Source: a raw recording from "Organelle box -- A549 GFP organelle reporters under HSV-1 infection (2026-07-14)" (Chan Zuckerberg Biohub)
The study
Live A549 human lung adenocarcinoma cells, each well carrying one GFP-tagged organelle marker, are filmed uninfected or infected with mCherry-tagged herpes simplex virus 1 (HSV-1) at MOI 3, on a spinning-disk confocal.

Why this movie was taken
It is one of 32 infected fields with this marker (18 uninfected fields are the controls), collected to compare organelle reporters with and without virus. Nobody chose it for what it shows. This is well D3, infected. Top left: GFP, named ATG101 (autophagosome formation sites) by the archive; the name is doubtful, as the pattern matches EDC4 (P-bodies) on other plates and two lines may have been swapped. Top right: label-free phase. Bottom left: viral mCherry, a signal that fills infected cells. Bottom right: Hoechst (DNA). GFP is a maximum projection that may not span the full cell depth; the others are single planes. Six frames, at 0, 3, 6, 9, 12 and 15 h after virus addition; 0.351 µm per pixel. Fluorescence is shown at gamma 0.7 with fixed contrast and can saturate; bleaching, drift and focus are uncorrected. Cells may move, divide or detach unseen between frames.

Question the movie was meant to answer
Do the GFP pattern, cell shape, nuclear DNA staining and viral signal change over 15 h after virus addition, and if so, when and in which cells?

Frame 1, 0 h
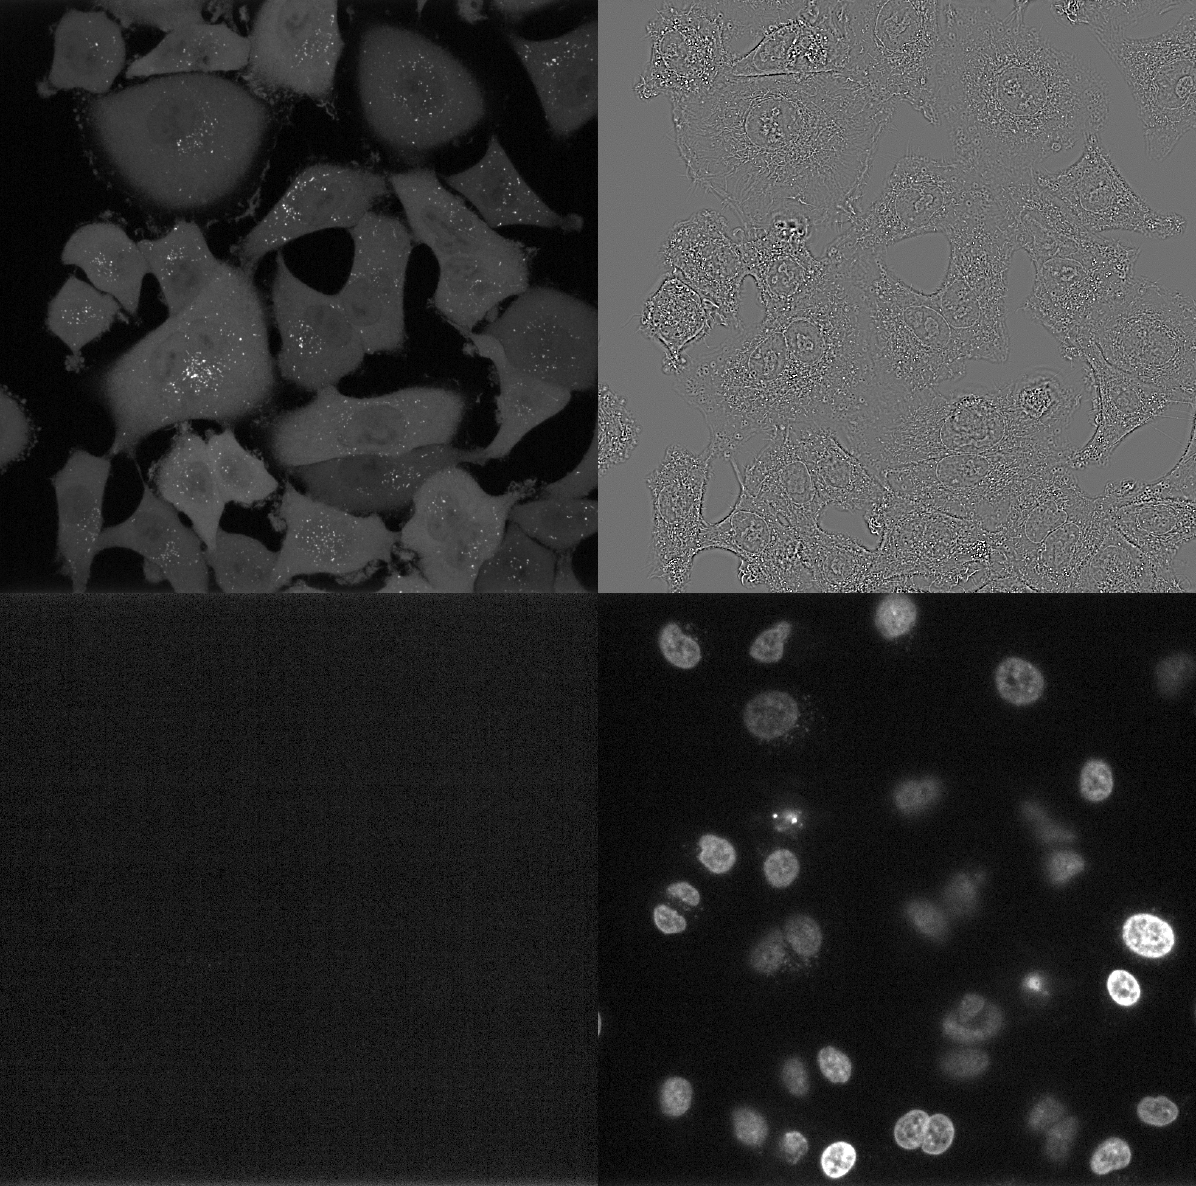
These A549 cells are an epithelial cancer line at the moment HSV-1 is added, and they still look like a healthy, adherent population. They lie flat with extended edges and many neighbour contacts, and their nuclei have smooth outlines and finely textured Hoechst staining. A few cells appear binucleate and some are very large, variation that predates any viral effect. Two small, condensed Hoechst-bright bodies, each beside a compact, rough structure in phase, are probably dying cells or remnants.

The GFP reporter is spread through the cytoplasm, dimmer in most nuclei, and concentrated in small puncta, often clustered beside the nucleus. If it is ATG101, the puncta would mark sites where ULK1 complexes start autophagosomes; if EDC4, P-bodies, where mRNA is decapped and stored. Their look here cannot settle which.

In other work, HSV-1 capsids dock at nuclear pores and release DNA, and viral genes are then expressed in waves while replication compartments displace host chromatin. The virus also counters autophagy and degrades mRNA, so either structure could respond. No cell shows viral mCherry above background, as expected before viral gene expression; this says nothing about which cells have taken up virus. This frame is therefore each cell's own baseline.

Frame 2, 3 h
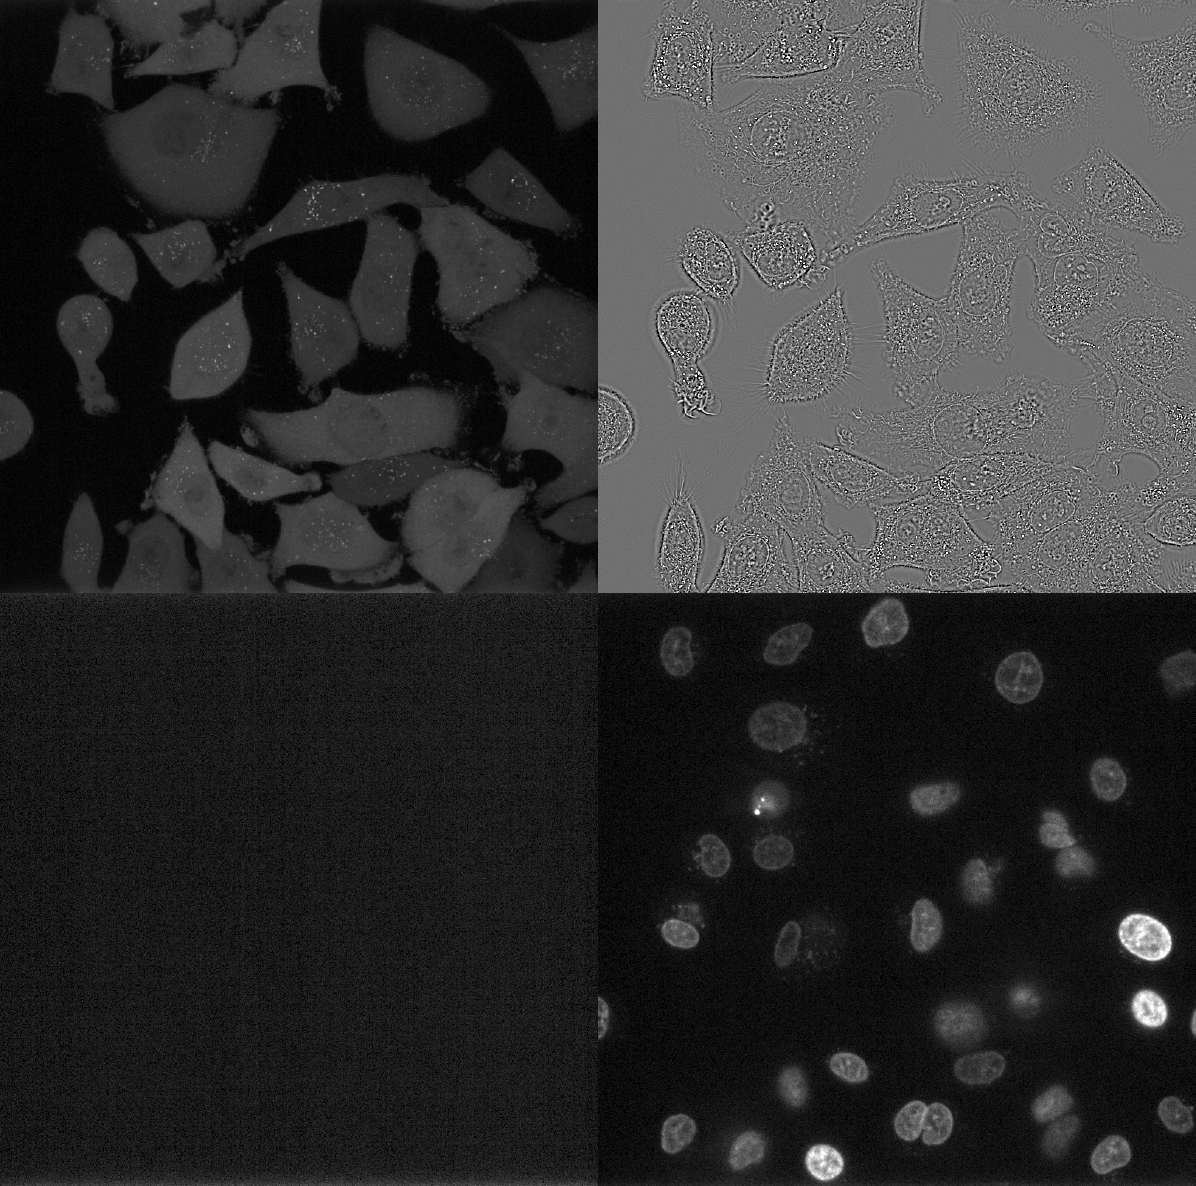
Many cells are pulling in their edges and loosening contact with neighbours, while others stay spread, so the response is uneven; the area covered by cells falls by about a sixth. The large cell with two nuclei and the densest puncta has contracted to a compact, tapered body with fine retraction fibres, and only one of its nuclei is now in focus. Nearby cells have rounded, one trailing a stalk still attached to the substrate. This probably reflects actomyosin contraction and loss of adhesion. Uninfected fields spread over the same interval, so ordinary motility is an unlikely cause; early infection is the likelier one, although something else added with the virus could act too.

Viral mCherry is still at background, so cell shape changes before reporter expression is detectable. The puncta persist but are dimmer in many cells. Uninfected cells lose visible puncta at least as strongly over these 3 h, so this early fading cannot be assigned to infection. Several nuclei show smoother Hoechst interiors with sharper rims, possibly early chromatin rearrangement, although more nuclei are now in focus, which would mimic this. No nucleus shows an obvious replication compartment.

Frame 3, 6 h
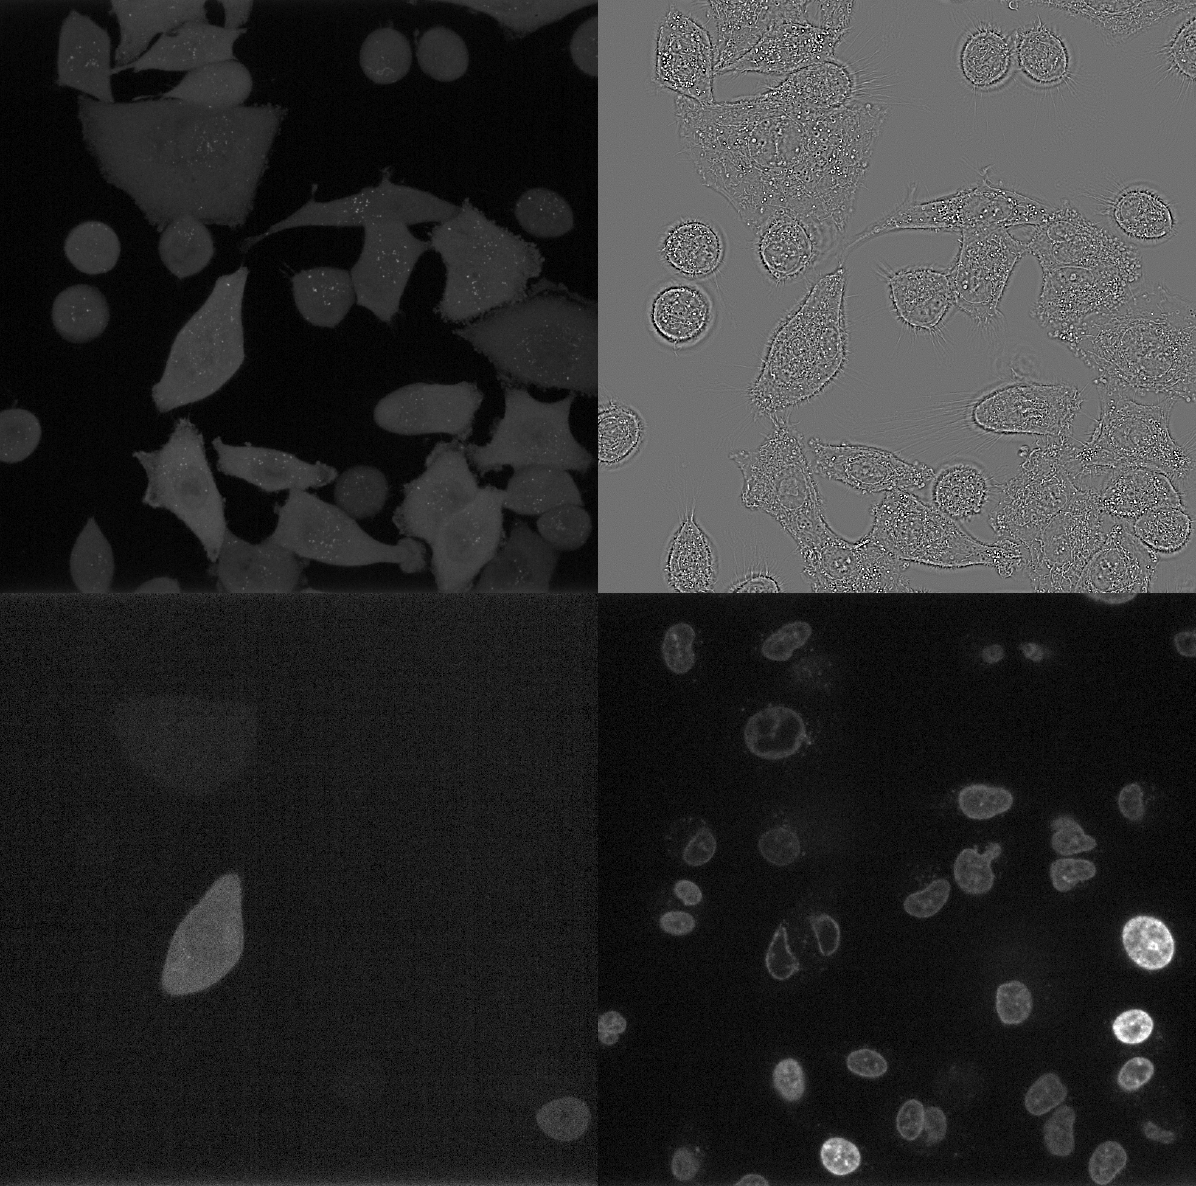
Viral gene expression has now become detectable, but only in a few cells. The compact binucleate cell leads: viral mCherry fills it, and both its nuclei, back in focus, have a dim Hoechst interior inside a sharp rim. Host chromatin has probably been pushed to the envelope by expanding replication compartments. The giant spread cell expresses mCherry faintly, its nucleus also rimmed; a rounded cell in a dense cluster is clearly positive too. In other work, onset of HSV-1 expression also varied by more than 3 h between cells infected together (PMC5671993). Such unevenness could reflect how many genomes each cell received, or its state.

About a quarter of the nuclei in cells without clear mCherry are rimmed as well, which uninfected nuclei almost never are, so chromatin may rearrange before the reporter can be seen.

Rounding and retraction have spread, opening gaps, whereas uninfected sheets keep closing theirs. Yet most rounded cells lack detectable mCherry while the giant positive cell remains flat, so shape does not report viral expression cell by cell. Two round neighbours with small nuclei where one spread cell lay suggest an unseen division.

Puncta have faded strongly in the brightest mCherry cell, while many negative cells retain them. Infection may be dispersing them there, but focus could contribute.

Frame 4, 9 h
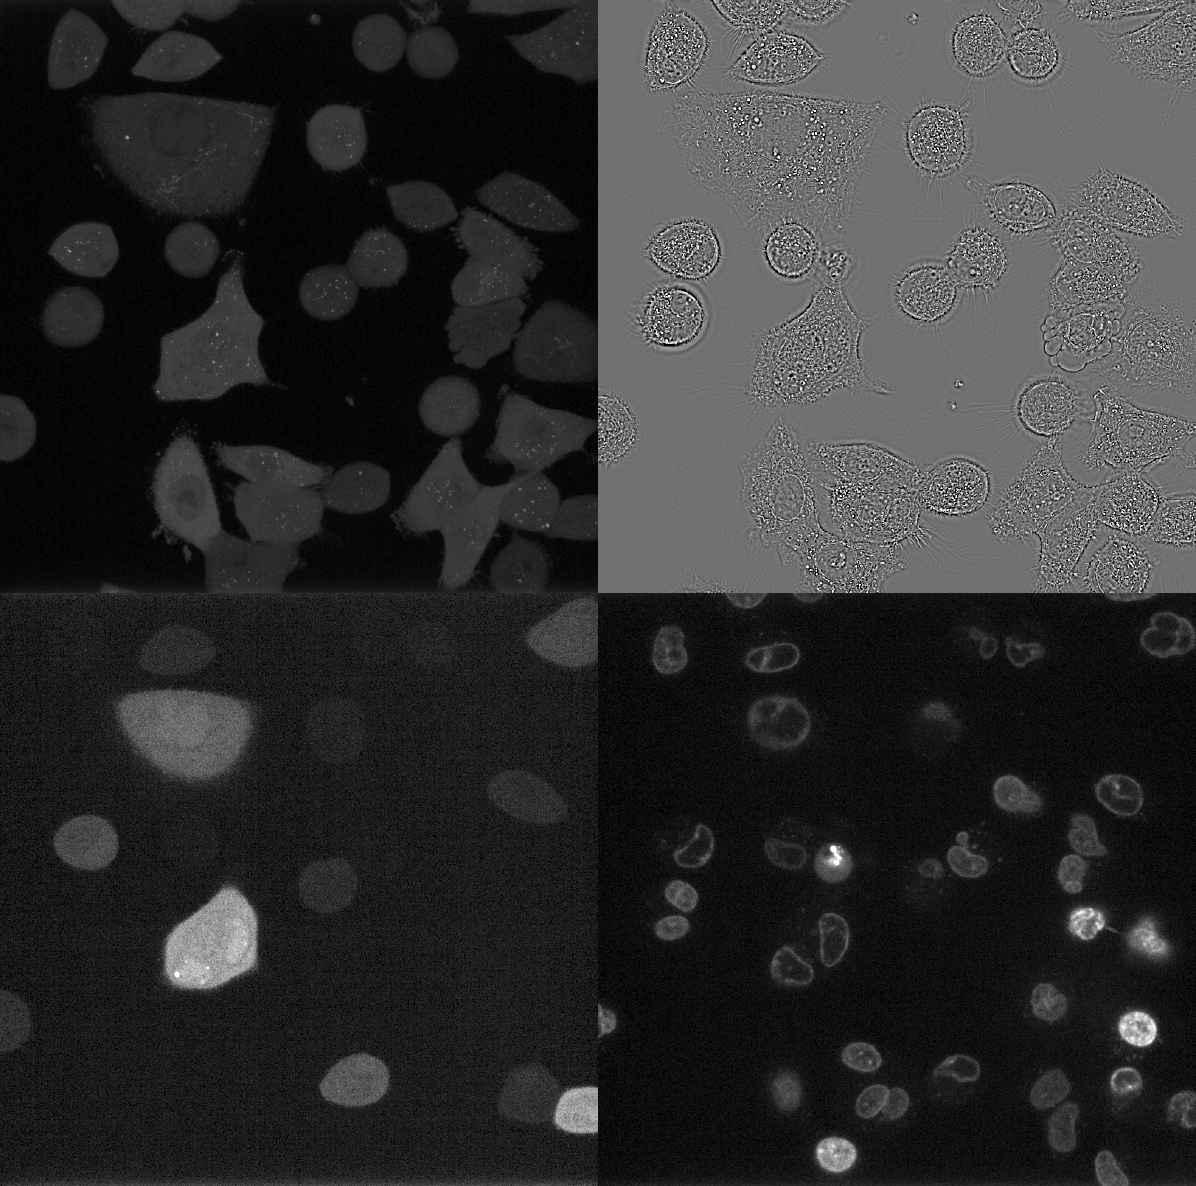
Viral gene expression has spread from three clearly detectable cells to about a dozen and keeps rising in the early ones, so infection is staggered by cell. Most in-focus nuclei of positive cells now have a dim Hoechst interior inside a sharp rim, against about a quarter in the rest, strengthening the link to probable replication compartments. In the leading binucleate cell, mCherry is stronger over both nuclei and in a few foci at the edge of one, so tagged product is probably accumulating there, though cell thickness could contribute.

That cell has spread again and shows distinct puncta, so their fading at 6 h was reversible or due to focus. The giant cell instead shows GFP threads up to about 20 µm long, of unclear identity. Positive and negative cells alike retain puncta.

Many cells are rounded whether or not they express mCherry.

The mCherry-negative cell with the largest, brightest nucleus has been replaced by two, each with clumped, bright chromatin and still joined by a fine Hoechst-stained strand. It has probably divided and failed to separate its chromosomes cleanly, leaving a chromatin bridge. One daughter is blebbing and the other is spread. A condensed body at the binucleate cell's tip is probably a dead remnant.

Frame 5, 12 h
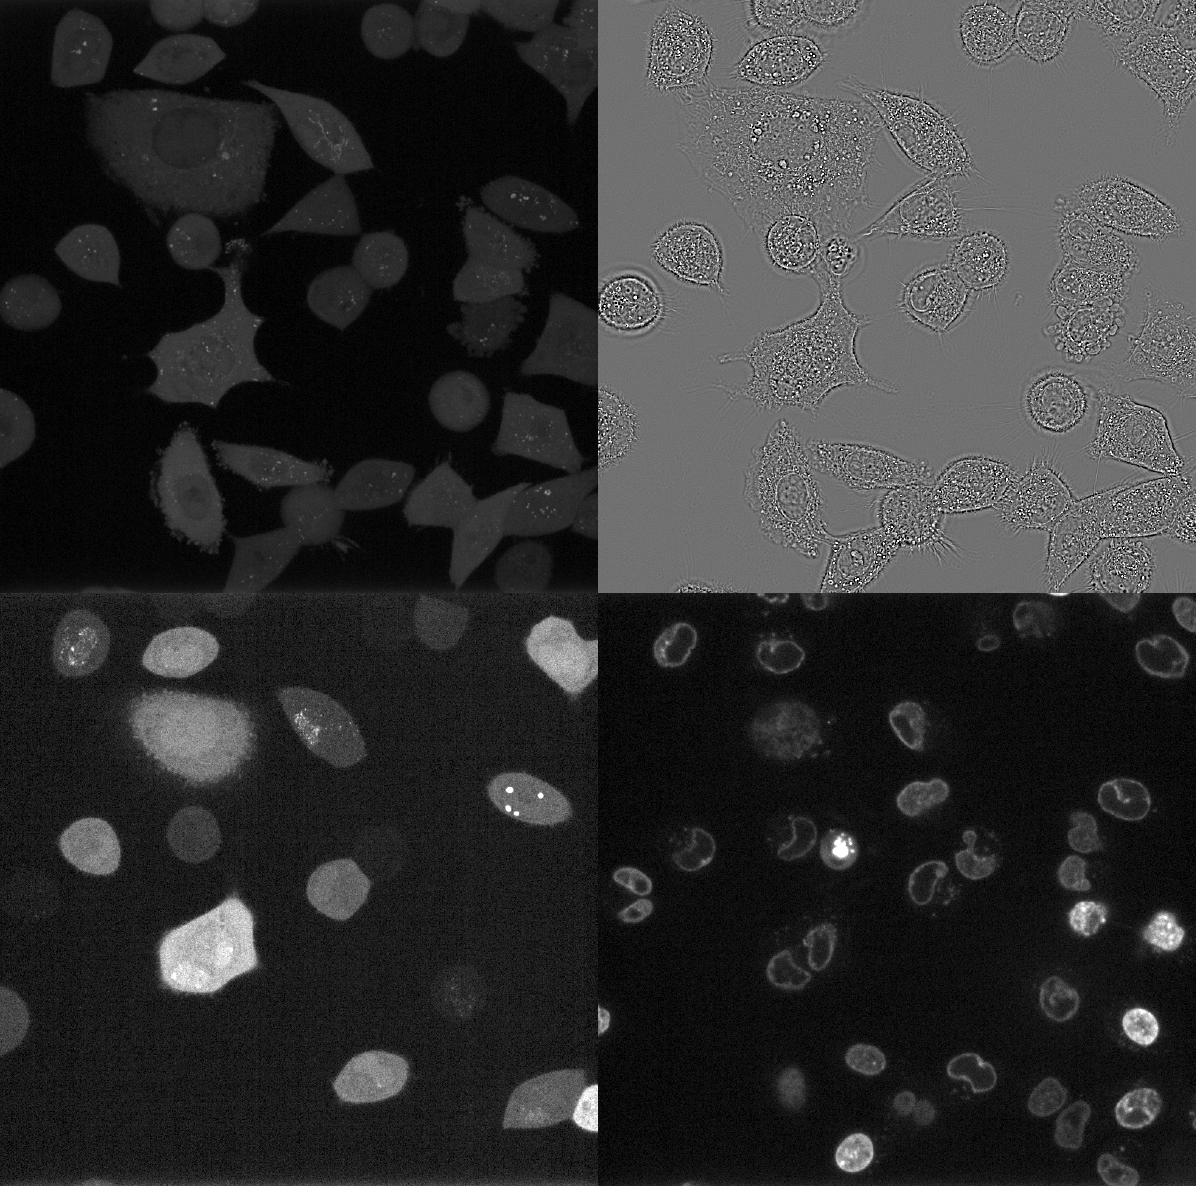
Infected cells are now concentrating viral product inside their nuclei. Several cells have gained mCherry foci that lie within the Hoechst-rimmed nucleus: many small specks in two cells, four large bodies in another and faint specks in a rounded cell whose nucleus is rimmed and partitioned. The leading binucleate cell has bright mCherry patches over both nuclei, supporting nuclear accumulation. These may be replication or assembly sites, or aggregates, as the tagged protein is unknown. Foci do not simply track expression: two of the speckled cells were barely or not detectable at 9 h, while some brighter cells remain diffuse.

mCherry has strengthened in most earlier positives and reached about twenty cells. More of their nuclei are rimmed, some indented.

A rounded, faintly positive cell has apparently respread into a speckled spindle, so rounding is reversible here rather than a committed cytopathic step. The two mCherry-negative sister cells keep clumped chromatin, and one still blebs.

GFP puncta remain in positive and negative cells. The spindle now contains a branched network of GFP threads beside its nucleus, while the giant cell's threads have given way to scattered puncta. The threads are therefore transient and arise at different times in different infected cells; they could be marker gathered along a filament or membrane system. They do not coincide with the mCherry foci.

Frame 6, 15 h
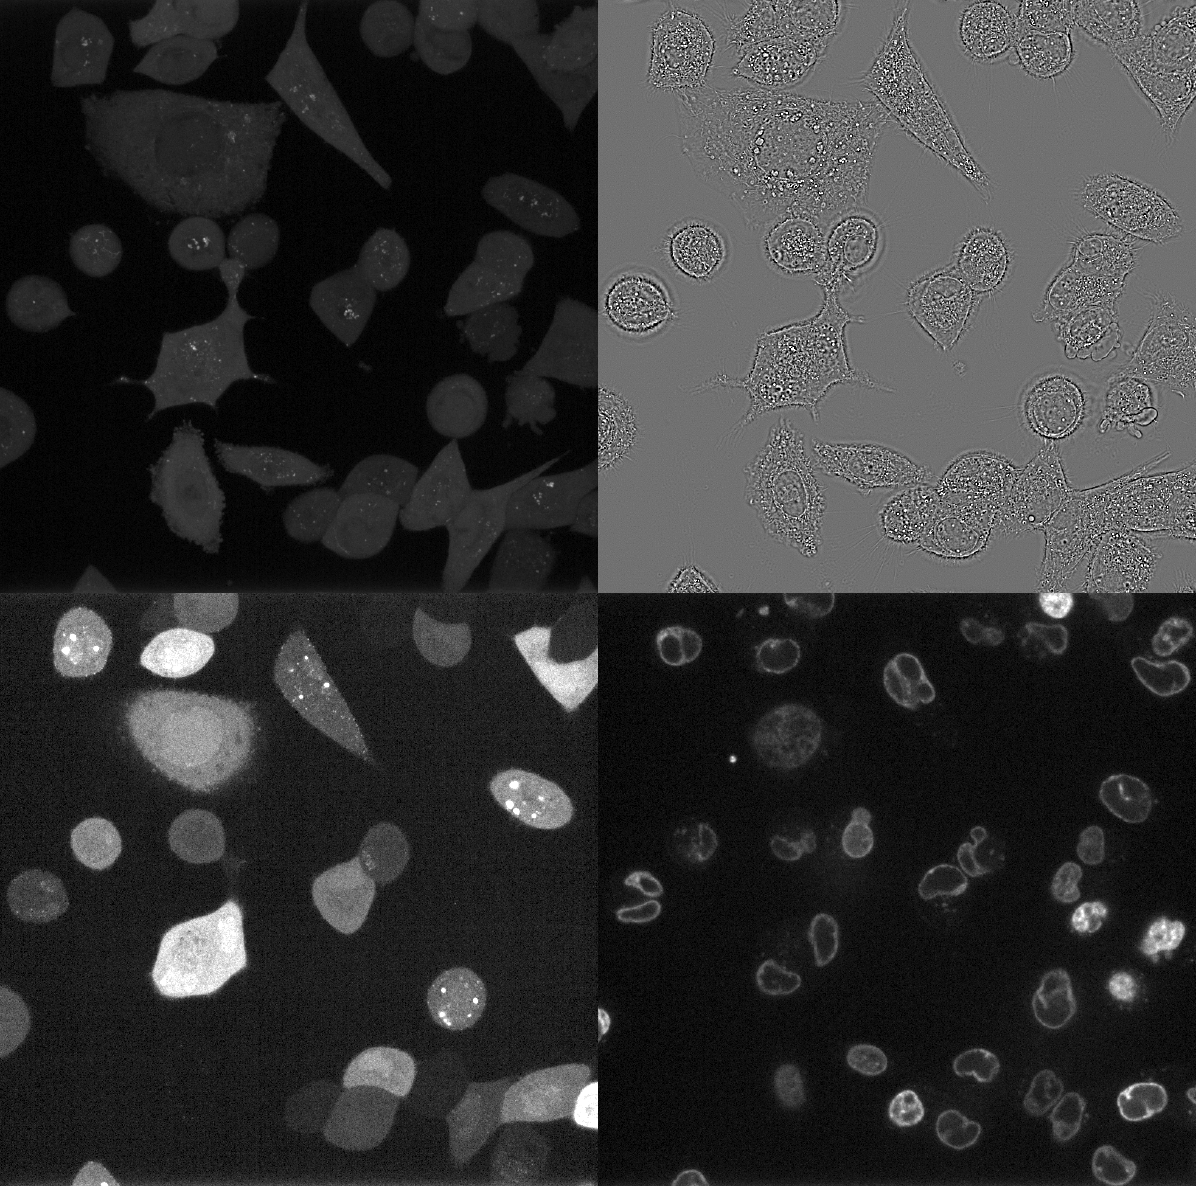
Viral product inside infected nuclei is consolidating from small specks into fewer, larger bodies. The two speckled cells now hold several big mCherry foci over the nucleus, the four-body cell has gained more, and the faint rounded cell has brightened and formed bodies along the inner margin of its rimmed, partitioned nucleus. Growth or fusion of assembly sites, condensates or replication compartments could explain this. The spindle also shows fine peripheral dots, perhaps tagged product or particles in the cytoplasm. Two round cells that were barely detectable at 12 h now carry small clustered specks, and a newly positive one is finely speckled, so cells appear to pass through this sequence at different times. Several very bright cells still lack discrete bodies, so abundance alone does not drive it.

Nearly thirty cells now express mCherry, most of those in the field. Most of their in-focus nuclei are rimmed; the few negative ones are not. The spindle elongates while other positives stay round. One mCherry-negative cell with a bright nucleus has shrunk and blebbed around compact chromatin, probably dying.

GFP puncta persist, forming tight clusters in some positive cells, and the spindle's threads have condensed into a few blobs; infection has not abolished the puncta. The diffuse reporter is now about 40% dimmer than at 0 h, equally in positive and negative cells, whereas uninfected fields largely hold theirs. Bleaching alone would not explain that; reduced synthesis of host-encoded protein could.

